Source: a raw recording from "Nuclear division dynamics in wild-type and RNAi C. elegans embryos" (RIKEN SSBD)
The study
A collection of 3D time-lapse DIC recordings of early C. elegans embryos, either wild type or with one gene silenced by RNAi, made to measure nuclear division dynamics.

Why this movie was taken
It is one of several wild-type (N2) recordings in the collection, with no gene silenced. It was not chosen for what it shows and may be uneventful. Imaging is label-free DIC, so there are no fluorescent markers and grey levels do not report any molecule. The six panels (three across, two down, in reading order) are focal planes of the same embryo, 3.5 µm apart, not six embryos; a nucleus can pass from one panel to the next. There are 180 frames, 40 s apart, from 0 to 119.3 min, at 0.158 µm per pixel. Time zero is the start of recording; time since fertilisation is not recorded. Anterior is not marked. No treatment during filming is stated. Each frame was shrunk and divided by its median brightness, so overall brightness changes over time cannot be interpreted. 22 frames are missing from this copy and appear black; these are gaps, not events.

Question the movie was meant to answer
When and where do nuclei divide in an unperturbed early embryo, and how are they arranged in space over time?

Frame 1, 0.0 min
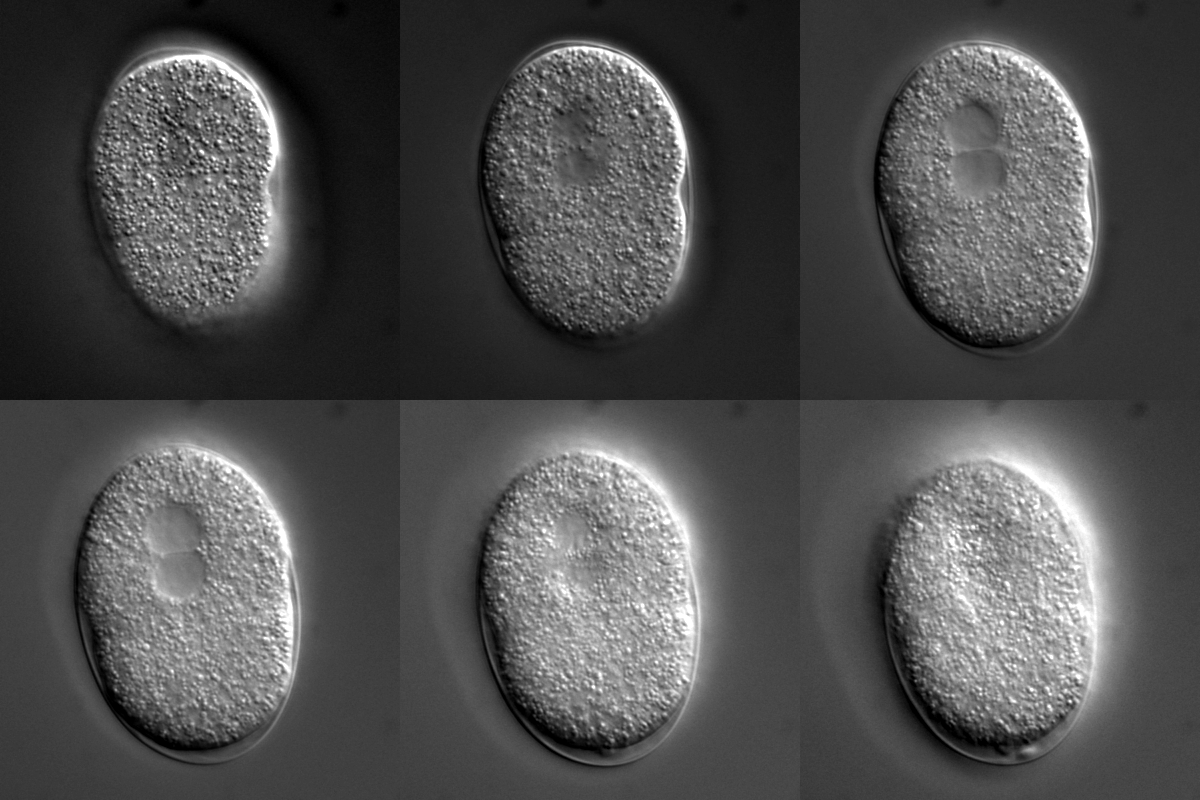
This is a one-cell *C. elegans* embryo (P0), a single fertilised egg inside a rigid eggshell. Yolk and lipid granules give its cytoplasm a rough DIC texture, and nuclei stand out as smooth discs because they exclude those granules. From other work, the sperm brings in the centrosomes and sets the posterior pole. Cortical actomyosin flow and PAR proteins then polarise the cell, while microtubules and dynein bring the egg and sperm pronuclei together. The recording follows unperturbed divisions, whose timing and placement provide a baseline for RNAi embryos.

The pronuclei have already met: two smooth, similarly sized discs press against each other along a flat interface in the middle focal planes, with both envelopes still apparently intact. The egg is therefore in late prophase, before the first mitosis. The pair lies well off-centre, and because pronuclei normally meet in the posterior half, the nearer pole is probably posterior. A small body at the far pole could be a polar body, which would fit. A shallow indentation on one flank is probably the remnant of the pseudocleavage furrow, a transient cortical contraction that normally relaxes around pronuclear meeting. Centration and rotation of the pair should come next, although the centrosomes cannot be clearly resolved here.

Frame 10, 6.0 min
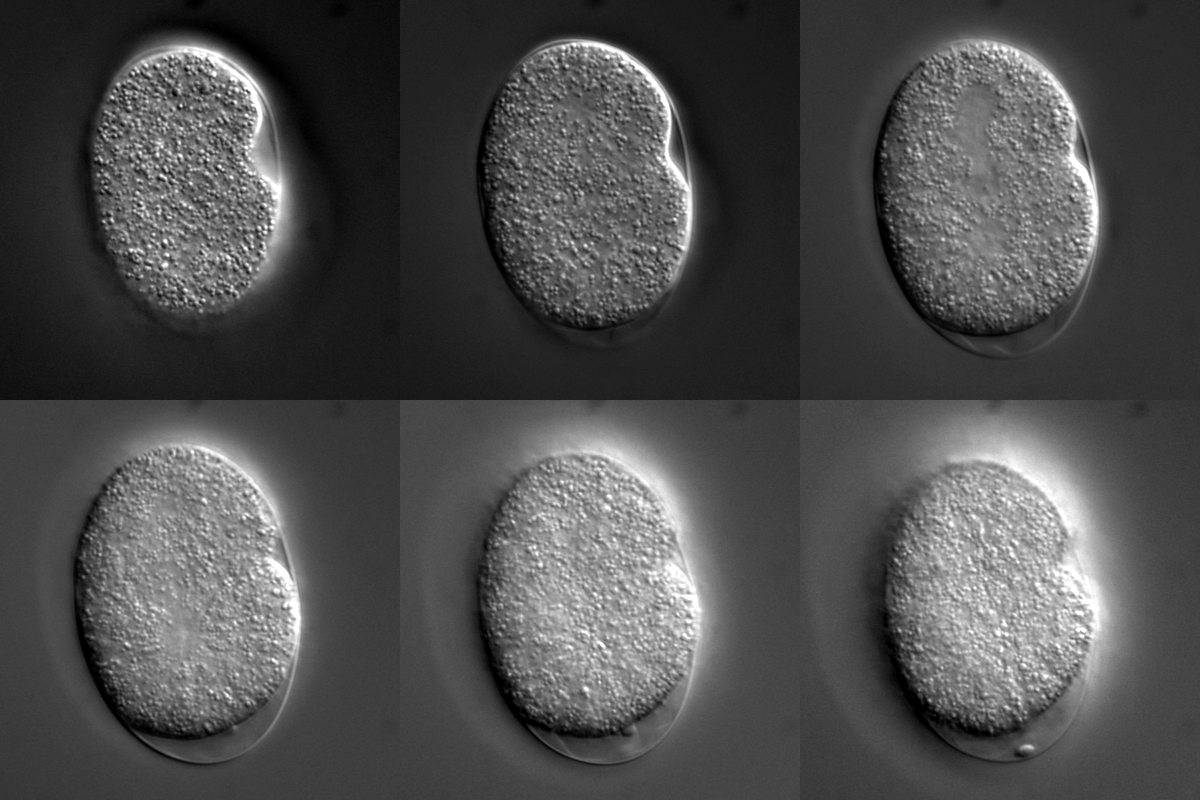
P0 has passed through mitosis and is now cleaving unequally. The pronuclear pair moved to the cell centre within 1.3 min and tilted by 2.0 min, presumably because dynein pulling on microtubules centres and rotates the centrosome–pronuclei complex. The smooth discs then lost their sharp outlines and shrank between 2 and 4 min, marking nuclear envelope breakdown and leaving only a small granule-free spindle region near the centre.

By 6 min, clear zones lie far apart along the long axis, so the spindle has elongated in anaphase. A deep furrow is ingressing mainly from one flank, a one-sidedness known in normal *C. elegans* zygotes; RhoA-driven actomyosin probably powers it. It lies nearer the pole where the pronuclei met, supporting that pole as posterior: the smaller cell there should become P1. In other work, stronger posterior cortical pulling through GPR-1/2, LIN-5 and dynein displaces the spindle this way. The earlier indentation vanished by 1.3 min, supporting a pseudocleavage remnant distinct from this furrow.

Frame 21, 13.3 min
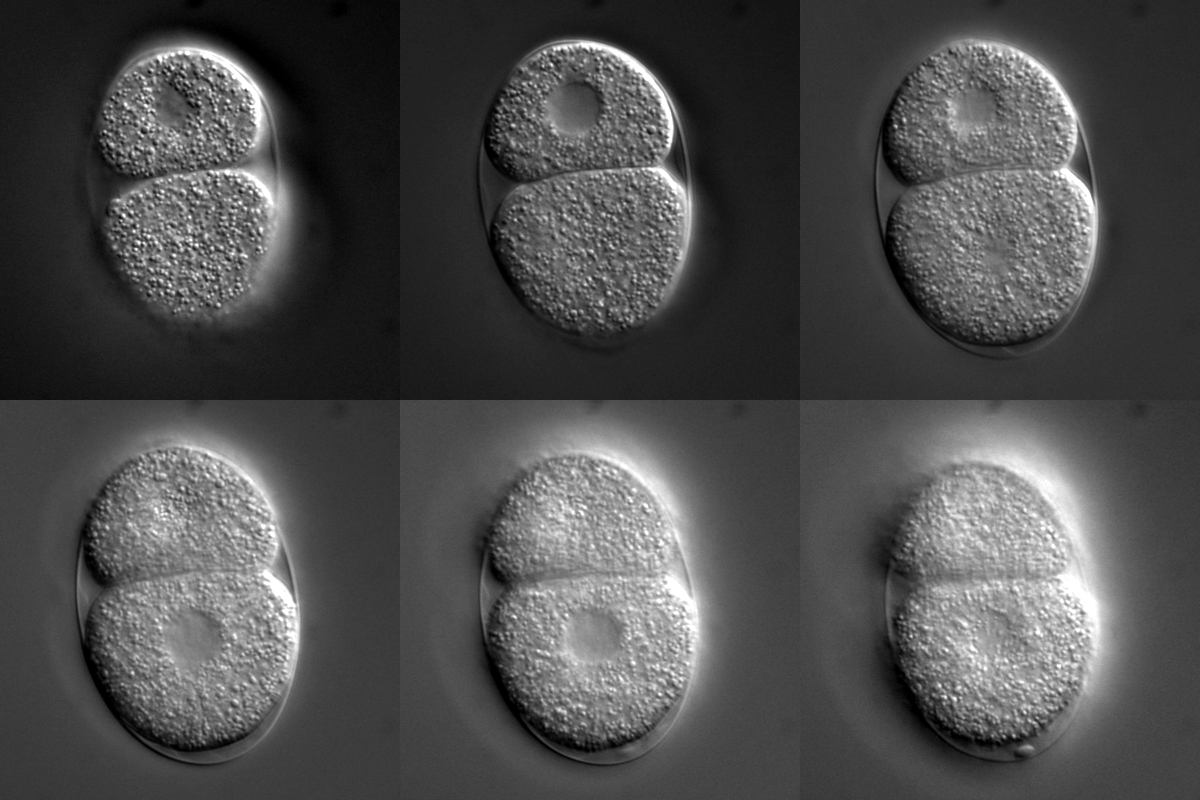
P0 has finished its first division, and the embryo is now a two-cell interphase embryo. The furrow went from a one-sided notch to a partition between 6 and 8.7 min, first in the upper focal planes and later in the deeper ones, so the ring closed unevenly. The smaller daughter lies at the pole where the pronuclei met, supporting its identity as P1. The larger, AB, has the probable polar body at its far end, fitting anterior.

Nuclear envelopes have re-formed: granule-free discs become distinct by about 9.3 min and then enlarge, presumably through nuclear import as chromatin decondenses. In other work, these cells go almost directly into DNA replication. AB's nucleus starts near the new partition and reaches mid-cell by 13.3 min, probably moved by centrosomal microtubules and dynein. P1's nucleus shifts about one plane upward, leaving the two roughly 10 µm apart in depth. The partition also becomes less oblique as both cells round up. Neither nucleus shows envelope breakdown yet.

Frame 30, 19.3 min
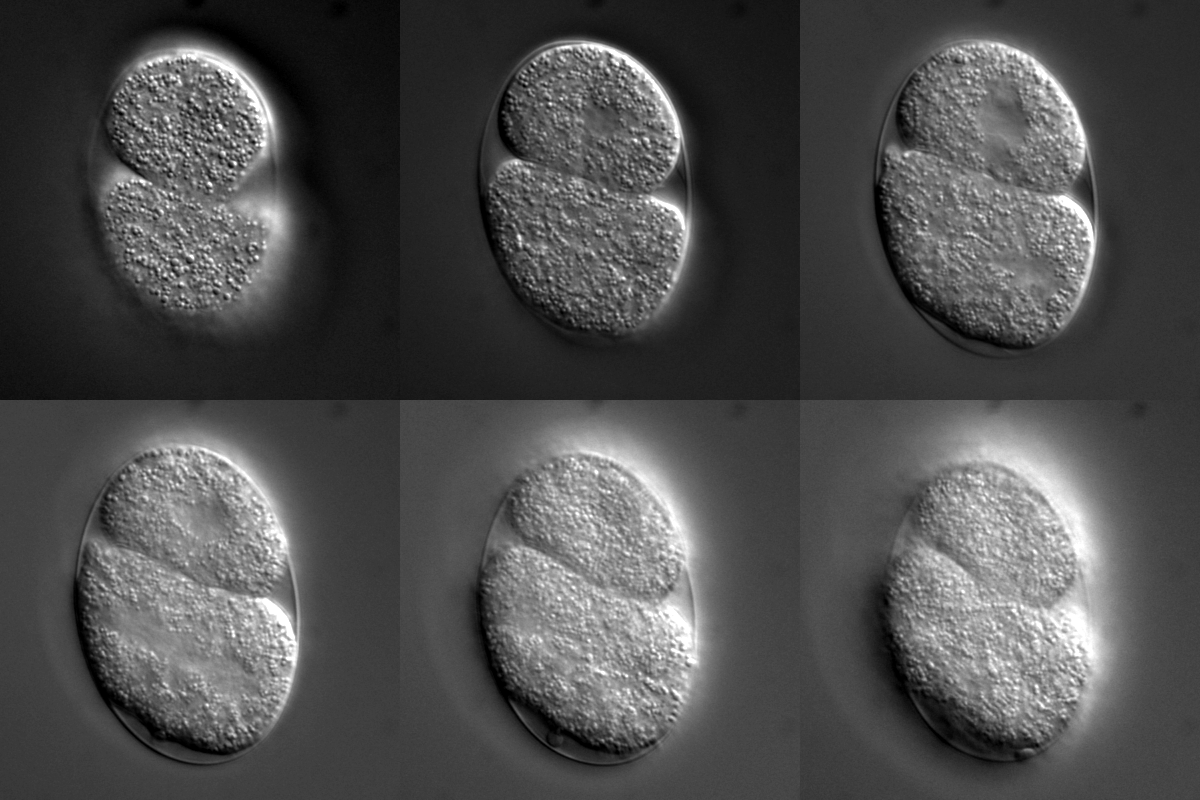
AB has entered mitosis ahead of P1 and is now in anaphase. AB's nucleus rose about one focal plane, then lost its sharp outline between 16.0 and 17.3 min, marking envelope breakdown, while P1's was still a distinct disc at 18.7 min. In other work this lag reflects more PLK-1 and CDC-25 activity in AB and a stronger replication checkpoint in P1. P1's clear area is now irregular and elongated, with a small extension toward AB. P1 is probably at or near envelope breakdown, with its centrosomes perhaps aligned along the long axis.

AB's clear zones have separated obliquely toward opposite flanks, one pole deeper than the other. Between 18.7 and 19.3 min AB skewed abruptly, sliding along one side of P1 and tilting the partition. In other work, counter-rotating cortical actomyosin flow in AB's two halves drives this skew, and altering that flow changes the skew rate without changing spindle elongation (PMC7394549); an elongating spindle confined by the eggshell could still contribute. The daughter on that side should become ABp, defining dorsal. AB's far margin has flattened, but no clear furrow is visible.

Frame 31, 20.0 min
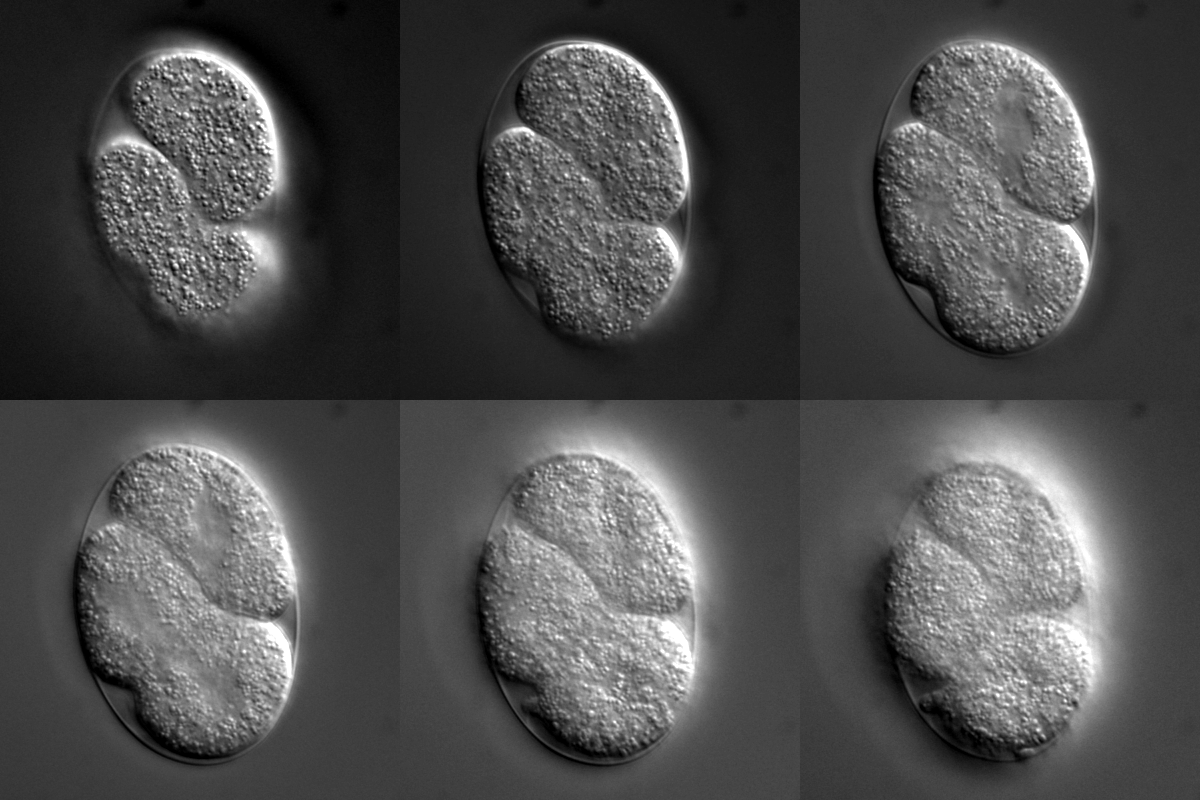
AB has begun cytokinesis: a sharp notch now cuts into its free anterior-flank margin, where there was only flattening at 19.3 min, in all but perhaps the uppermost plane. The notch lies between the two separated clear zones, as expected if anaphase spindle signals activate RhoA and an actomyosin ring there. P1 bulges into the opposite side of AB, but granular cytoplasm still runs between the future daughters, so the ring is far from closed.

The skew has increased strongly within 40 s. One AB half has slid further along P1's flank while P1 shifted toward the other side, so the AB–P1 contact now runs steeply oblique. This strengthens the reading of the sliding half as future ABp and its side as dorsal, with the other half as ABa. The burst coincides with the start of furrowing, the time at which chiral cortical flow turns AB in other work (PMC7394549); crowding of the long cell inside the rigid shell may add to it.

P1's clear region is now elongated and poorly bounded, crossed by a faint line that may be a metaphase plate. It is probably in mitosis, but shows no furrow.

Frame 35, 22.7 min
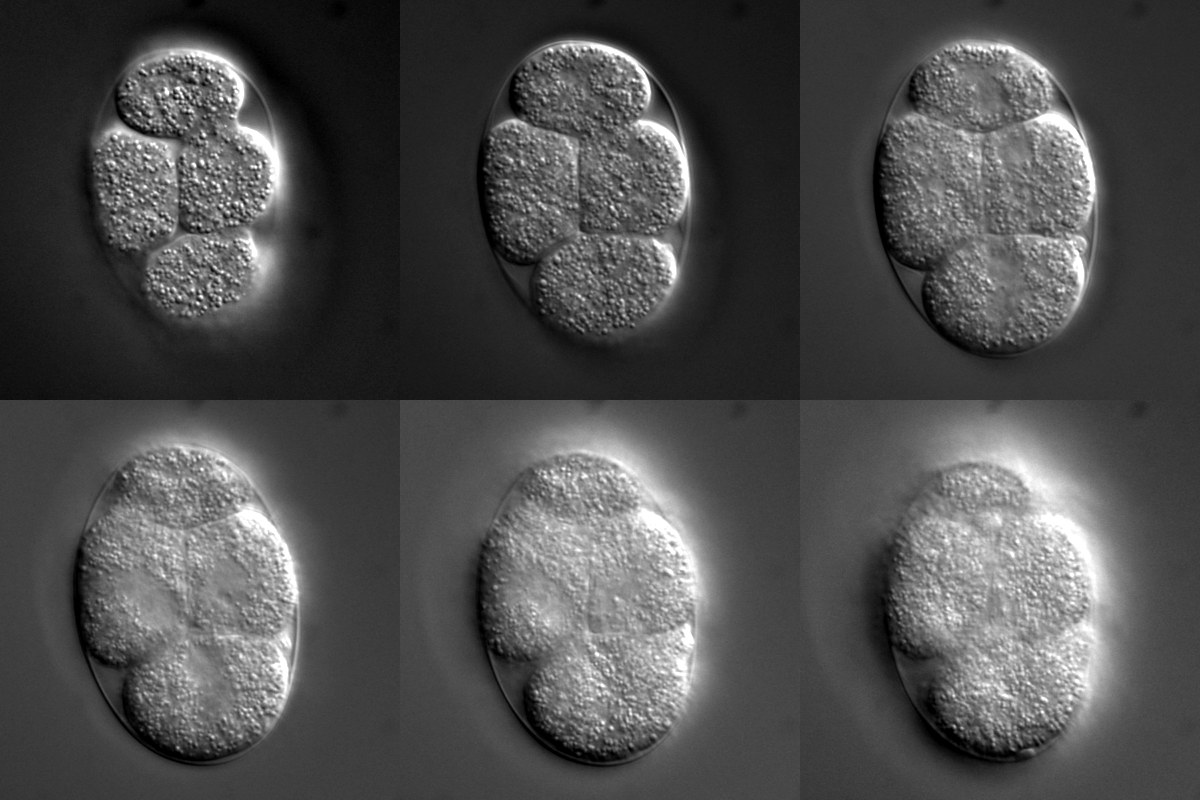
The embryo has gone from two cells to nearly four. AB's furrow cut through the uppermost plane by 20.7 min, while granular cytoplasm still joined its halves in the middle planes. A partition crosses most planes by 22.0 min, so the ring probably closed inward around the spindle midzone.

P1's clear region lengthened along the cell between 20.7 and 21.3 min, supporting the metaphase reading at 20.0 min and indicating anaphase. Its furrow appeared by 22.0 min, about 2 min after AB's and well advanced in the deepest planes. A granular neck still links its daughters in the upper planes.

The smaller end daughter should be P2 and the larger EMS, reflecting P1's inherited polarity. ABp and EMS now meet along a flat face, separating ABa from P2. In other work, this rhomboid contact pattern lets P2's APX-1 activate GLP-1/Notch in ABp but not ABa, while P2 sends Wnt to EMS. The daughters' clear zones lack sharp outlines, so nuclei are probably just re-forming.

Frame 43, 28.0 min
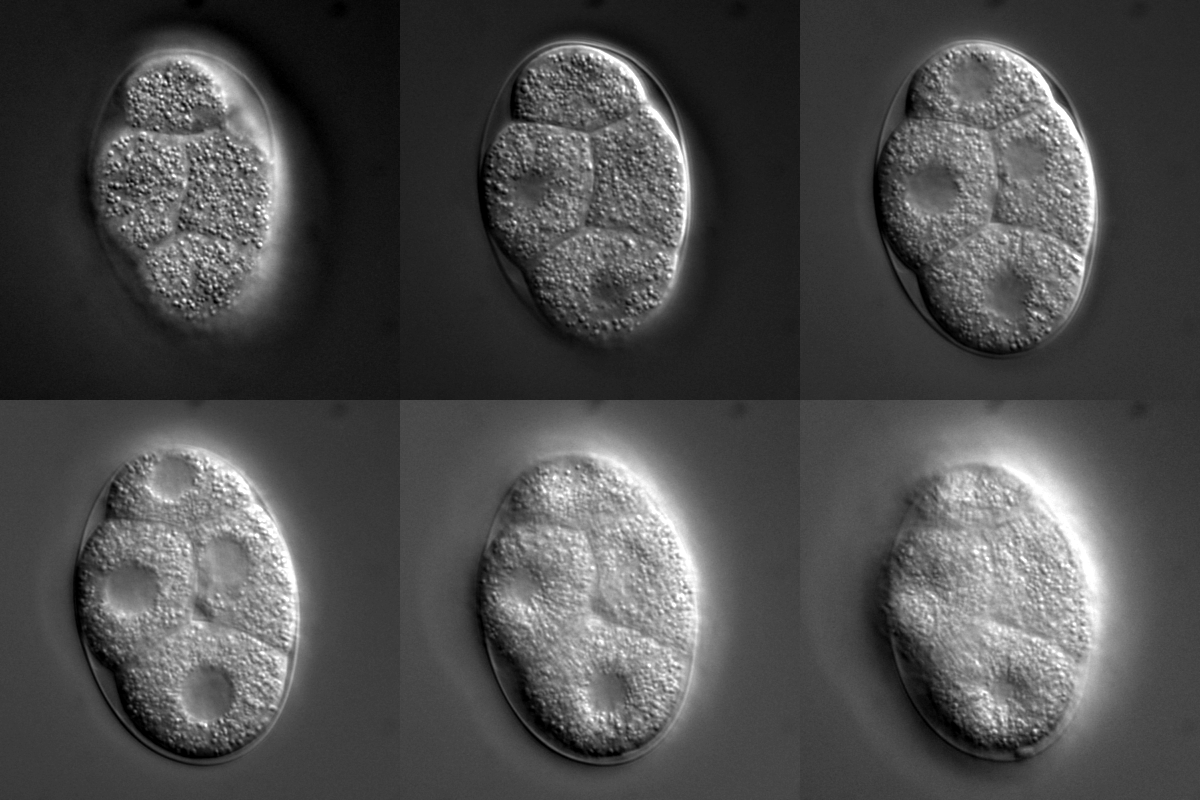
The embryo has completed P1 cytokinesis and is now a four-cell interphase embryo. The granular neck between P2 and EMS thinned by 23.3 min and was replaced by a boundary by 24.7 min. Nuclei re-formed as discs by about 24.7 min, clearest in ABa, ABp and P2, then enlarged and sharpened, presumably by nuclear import as chromatin decondenses. All four still have distinct outlines, so none shows envelope breakdown.

The nuclei also changed depth: ABp's rose about one plane while ABa's moved deeper. Between 26.0 and 28.0 min the cells shifted too: the EMS–ABa boundary, nearly transverse before, became oblique, and the junctions drew into curved faces meeting at threefold corners. Falling cortical tension after cytokinesis and adhesion within the rigid shell probably favour this packing; partial rolling of the embryo could explain some of the depth change.

A small dark spot near the ABp–ABa–EMS junction may be the AB midbody remnant, which EMS engulfs in other work, or simply a gap.

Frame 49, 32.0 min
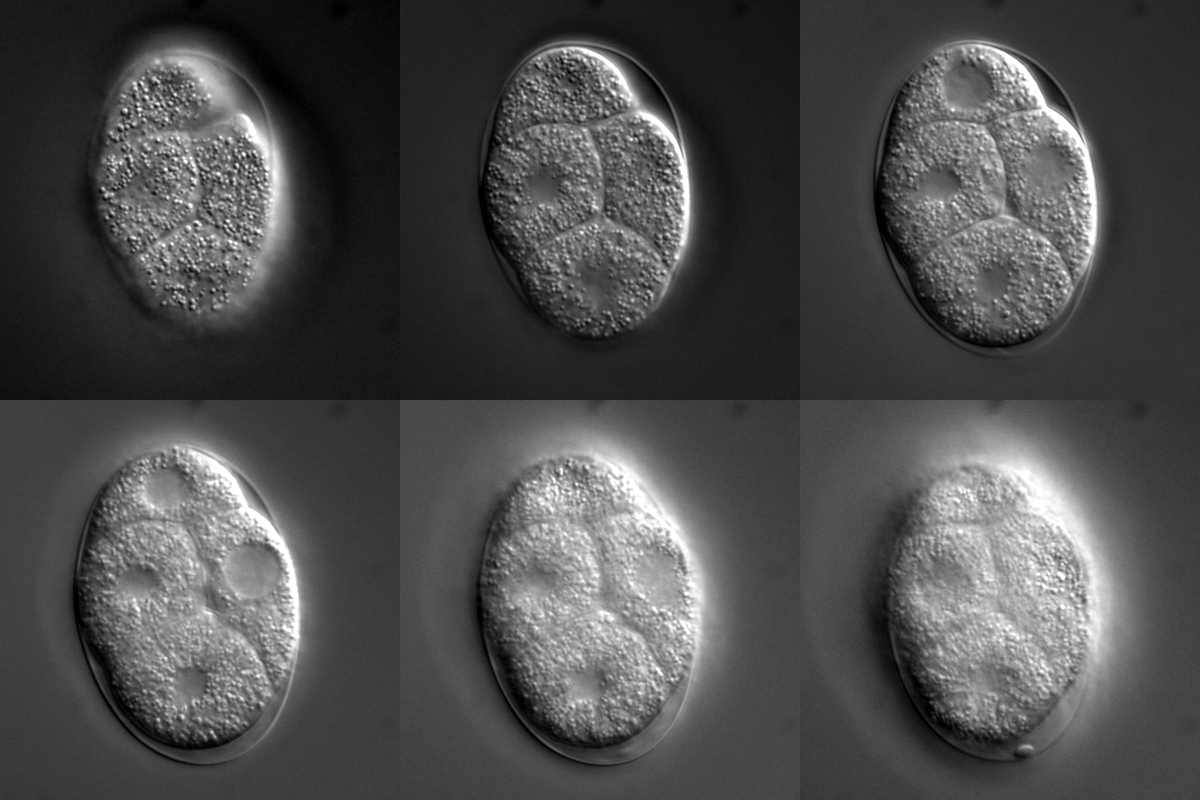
ABa and ABp have entered mitosis almost together, while EMS and P2 remain before envelope breakdown. Both AB daughters still held broad nuclear discs at 30.7 min, but by 32.0 min these had collapsed to small, poorly bounded clear areas, so their envelopes broke down within that window. That is about 14–15 min after AB's own breakdown. EMS and P2 still have crisp round nuclei, extending the lineage lag seen between AB and P1, probably through the same inherited differences in mitotic regulators and checkpoint strength. No furrow or anaphase separation is visible yet.

EMS's nucleus has moved from beside ABp toward its free flank, perhaps pulled by centrosomal microtubules and dynein. The cells also repacked: P2 shifted toward ABp's side, opening a groove against EMS, while the notch between ABa and ABp flattened. ABa now bulges roundly into its neighbours, consistent with actomyosin-driven mitotic rounding, although slight rolling within the shell could contribute.

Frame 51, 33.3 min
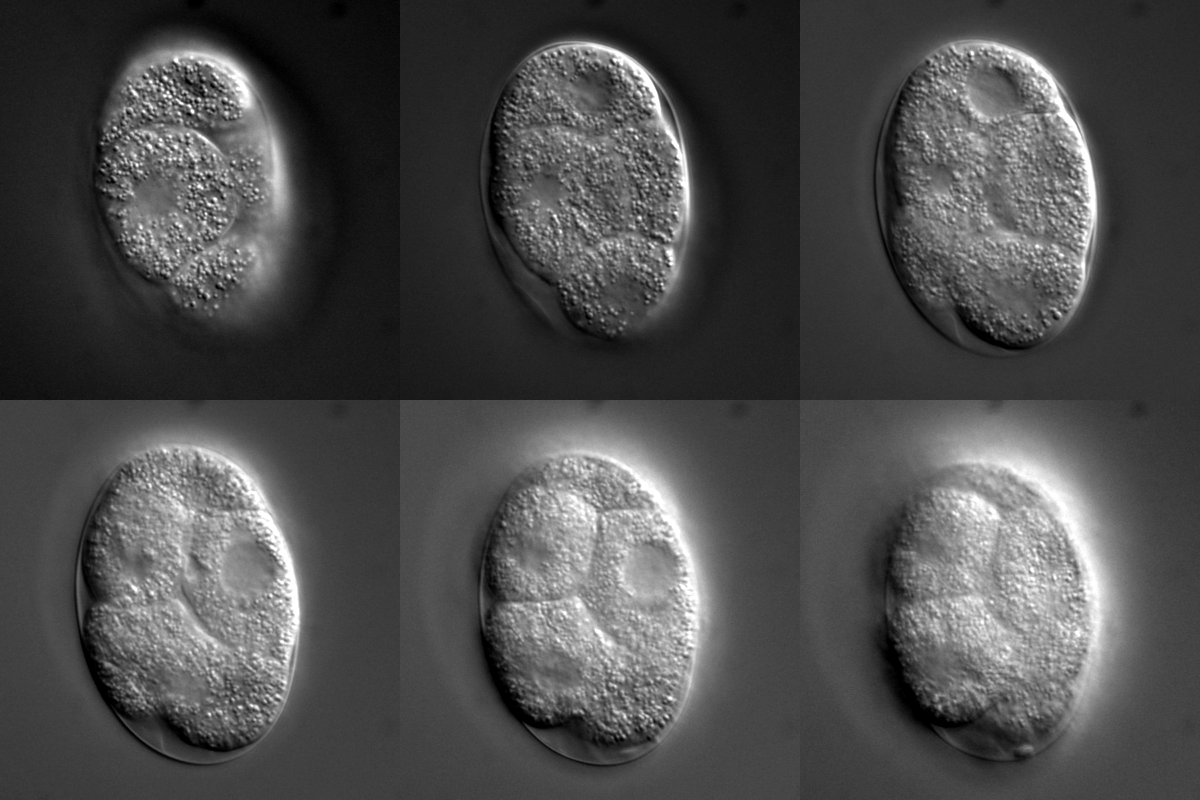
ABa and ABp have entered anaphase nearly together and are skewing, the step that breaks left–right symmetry in *C. elegans*. Each cell's clear zones now lie in different focal planes, so the spindles run largely through depth. ABp's upper half has shifted toward the anterior and its deeper half toward P2. ABa's upper half has shifted toward EMS's side and its deeper half toward ABp's side. EMS's nucleus barely moved, so whole-embryo rolling alone does not explain this.

In other work, chiral actomyosin cortical flows, with spindle elongation, drive this skew, and the left daughters end up more anterior. If the upper plane is the viewer's side and the image is not mirrored, ABp's upper half is future ABpl, giving normal handedness.

A notch at ABa's anterior margin, absent at 32.0 min, is probably its cleavage furrow, still incomplete. EMS and P2 keep distinct nuclei, so neither shows envelope breakdown. P2 has flattened, closing its groove with EMS, presumably squeezed by the elongating AB cells.

